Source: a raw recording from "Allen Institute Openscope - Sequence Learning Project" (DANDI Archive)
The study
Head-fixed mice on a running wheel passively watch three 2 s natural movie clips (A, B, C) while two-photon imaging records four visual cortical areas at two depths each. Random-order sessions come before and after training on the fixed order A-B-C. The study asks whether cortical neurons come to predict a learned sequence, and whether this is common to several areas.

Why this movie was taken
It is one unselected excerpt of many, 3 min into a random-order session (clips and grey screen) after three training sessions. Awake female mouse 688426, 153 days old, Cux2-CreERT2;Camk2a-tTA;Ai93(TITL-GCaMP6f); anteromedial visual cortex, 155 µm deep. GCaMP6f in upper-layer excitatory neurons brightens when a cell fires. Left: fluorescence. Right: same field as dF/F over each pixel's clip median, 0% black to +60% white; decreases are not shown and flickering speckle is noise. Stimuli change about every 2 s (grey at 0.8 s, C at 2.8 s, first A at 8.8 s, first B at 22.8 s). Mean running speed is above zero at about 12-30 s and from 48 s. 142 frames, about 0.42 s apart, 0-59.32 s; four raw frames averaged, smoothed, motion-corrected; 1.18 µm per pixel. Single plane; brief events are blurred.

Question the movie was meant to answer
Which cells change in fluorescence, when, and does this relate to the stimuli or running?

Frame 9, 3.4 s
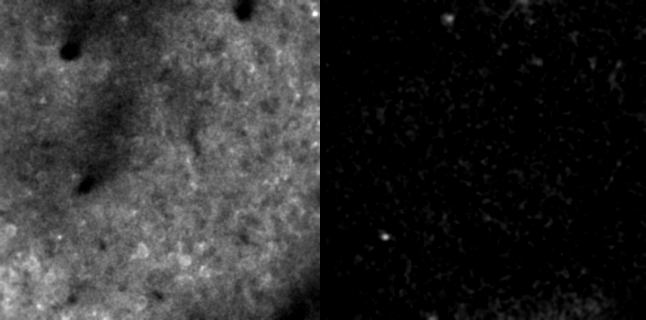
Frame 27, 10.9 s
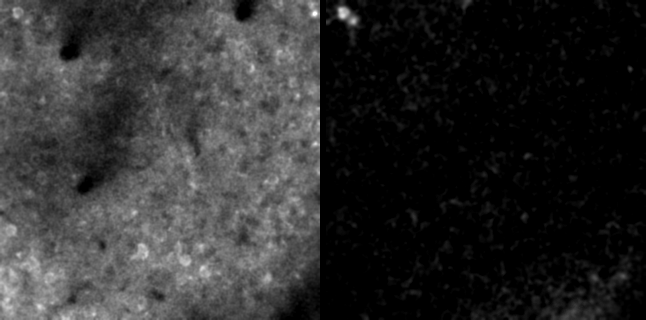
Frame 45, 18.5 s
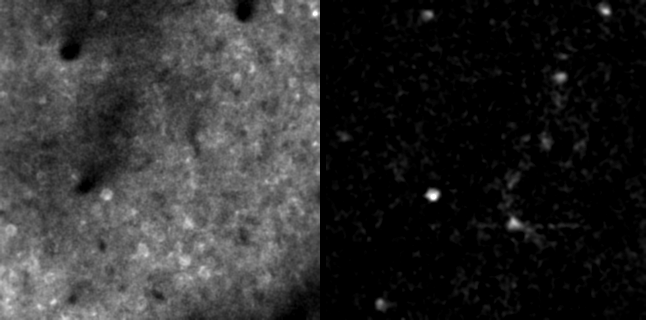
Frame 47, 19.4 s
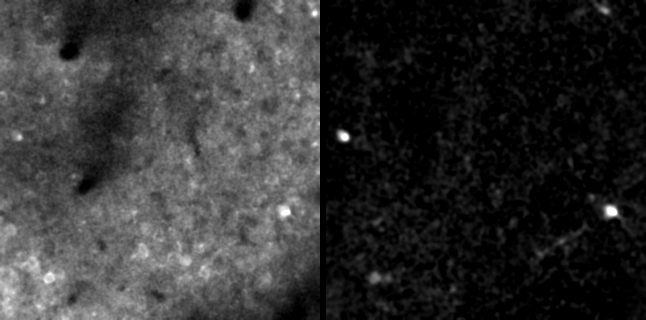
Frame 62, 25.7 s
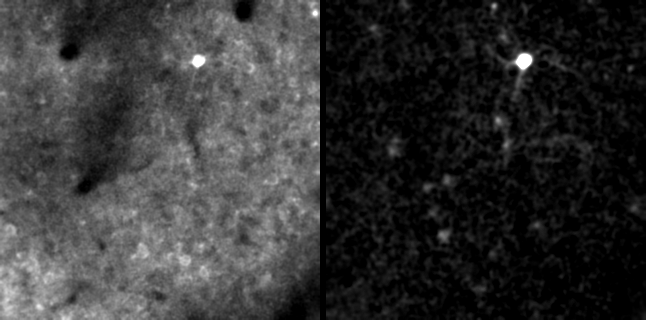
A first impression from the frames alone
Separate co-active pairs seem to occupy different phases of the 2 s stimulus cycle, whatever is on the screen. Seen: the triangular/lower-vessel pair fires together at 2.1, 14.3, 18.5, 32.4 and 38.3 s, always about 1.3-1.7 s after a scheduled 2 s boundary. The upper-right/right-edge pair fires at 31.6, 37.4 and 41.7 s, about 0.6-0.9 s after one. The third pair fires at 17.2, 21.0 and 59.3 s, about 0.2-0.4 s after one. Within each of the first two pairs the events span clips and grey. The pairs were first noted for firing together, not for phase, so the phase match is partly independent of how they were picked. Inference: small ensembles may tile elapsed time within the learned 2 s period, carrying timing but not clip identity. Three to five events per pair, coarse frames and post hoc reading leave chance open.

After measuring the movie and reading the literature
Clip-tuned cells hidden by a 22-second label shift
Two of the three cell pairs only seem to fire at fixed moments "whatever is on the screen": the stimulus list supplied for this session appears about 22 s (11 presentations) early relative to the imaging, and once it is shifted both pairs follow one movie clip, while the third pair has too few events to assign.

The first reader saw pairs of upper-layer cells each keeping to one part of the 2 s stimulus cycle across clips and grey, and inferred ensembles that mark elapsed time without clip identity.

The timing is real: 11 of 11 stated joint events are present. It is not chance at the population level, since locking to 2.00 s far exceeds jitter controls and recurs in four of five other movies.

The interpretation fails for two pairs. Their cells skip most cycles and choose the same presentations: the right-edge cell first, then pair 1. Presentations fall into reproducible population classes that bear no relation to the listed stimuli. When the list is slid along the movie, agreement jumps at 11 presentations, about 22 s (z 8.0). The other excerpt of this session, an hour later, peaks at the same shift (z 5.5), while two of two random-order movies from other mice peak at zero. No permuted list in 3000 matched both excerpts this well at a common lag. Shifted labels are decoded in 18 of 19 and 17 of 19 presentations, listed ones in 5 and 6. Patterns transfer between excerpts only when both lists are shifted.

With shifted labels, the upper-right, right-edge and triangular cells fire in clip A, 3 of 3, and the lower-vessel cell in 2 of 3; the third response of pair 1 is weak. None exceeds z 4 in the 16 other testable presentations. The first 22 s cannot be labelled directly, but templates from the other excerpt call the three early pair-1 presentations A, 3 of 3. Those templates are imperfect: 14 of 19 correct, one early A call without pair firing, and one grey call where a late-B cell fired.

Limits come from the same call. The third pair cannot be assigned. Of 29 cells with enough events only 8 are mainly tied to one clip, though chance gives about one. Events of one cell in different clips still share phase weakly (0.30 against 0.63 within a clip), so some cells may answer any clip onset or keep time; three or four events each cannot decide. Sessions with jittered durations would.

Movie-locked firing is established in AM-PM (PMC10619982) and V1 (PMC8397750). Timing activity in grey after training is reported elsewhere (PMC10849505).

Averaging and smoothing cannot produce these results. Pairing the excerpt with its event list could have introduced the offset, as could the archived table; I could not open the raw file. Until checked, claims from this session about grey-screen, predictive or clip-invariant activity are unsafe.

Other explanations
- Clip-independent timing ensembles: about 2% for pairs 1 and 2. They fire in A 2-3 of 3 and above z 4 in 0 of 16 other testable presentations. For pair 3 the idea is neither supported nor excluded: its only testable joint event (59.3 s) follows a B, (144,106) follows B in 2 of 4 cases, and the label before its 21.0 s event is unknown. Jittered durations would be the decisive test; not available.
- Chance or post hoc phase choice: under 1% for population locking. Three events per pair alone would be weak.
- A 22 s neural memory: under 1%. Other random-order sessions respond at zero lag, 2 of 2.
- Running or motion: unlikely, about 1%. Events occur at rest and during running. In the main movie image change follows running at 0 to -3 s (r 0.65-0.70), not +21 s (-0.20), hinting that stimulus labels alone are shifted; but the same measure showed no such peak in the other three movies tried, so it is only a hint.
- Processing or excerpting: four-frame averaging (0.42 s) blurs onsets but cannot create a 2.00 s rhythm or classes matching a list at one lag. Traces came from the fluorescence panel, not the clipped dF/F panel; baselines are medians of one minute, which also cannot. Cutting the excerpt or pairing it with its event list COULD have caused the offset, and this cannot be separated here from a fault in the archived file.

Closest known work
Nearest: PMC10619982 (opened, passages): 97% of LGN, V1 and AM-PM neurons have movie-fields, independent of running. Same areas and phenomenon; differs in electrophysiology and longer movie.
PMC8397750 (opened, passages): mouse V1 L2/3 cells give sparse, time-precise episodes to repeated clips; differs in area and question.
PMC10849505 (opened, passages): temporally specific activity in grey after sequence training in V1 L2/3, nearest to the first reader's idea; differs in gratings, fixed order and true grey.
PMC13496207 (opening only): intrinsic timing ramps in visual and parietal cortex.
Left as new: nothing biological; only the apparent label offset of this session, for which searches 21 and 25 found no report.

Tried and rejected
- Pairs as independent phase evidence: rejected, pair 1 and the right-edge cell share presentations.
- Chance: rejected for the population.
- Mean purity: shifted 0.53 against null 0.41 ± 0.04, but listed labels also gave 0.63 against 0.54 ± 0.05, and again 0.54/0.41 and 0.61/0.54 with onsets. It does not discriminate well and is not used; the count of cells at least 75% in one clip does (8/29, p < 0.001, against 6/29, p 0.36).
- Statement that the third pair probably follows a clip: withdrawn.
- Running-lag test: no positive control.

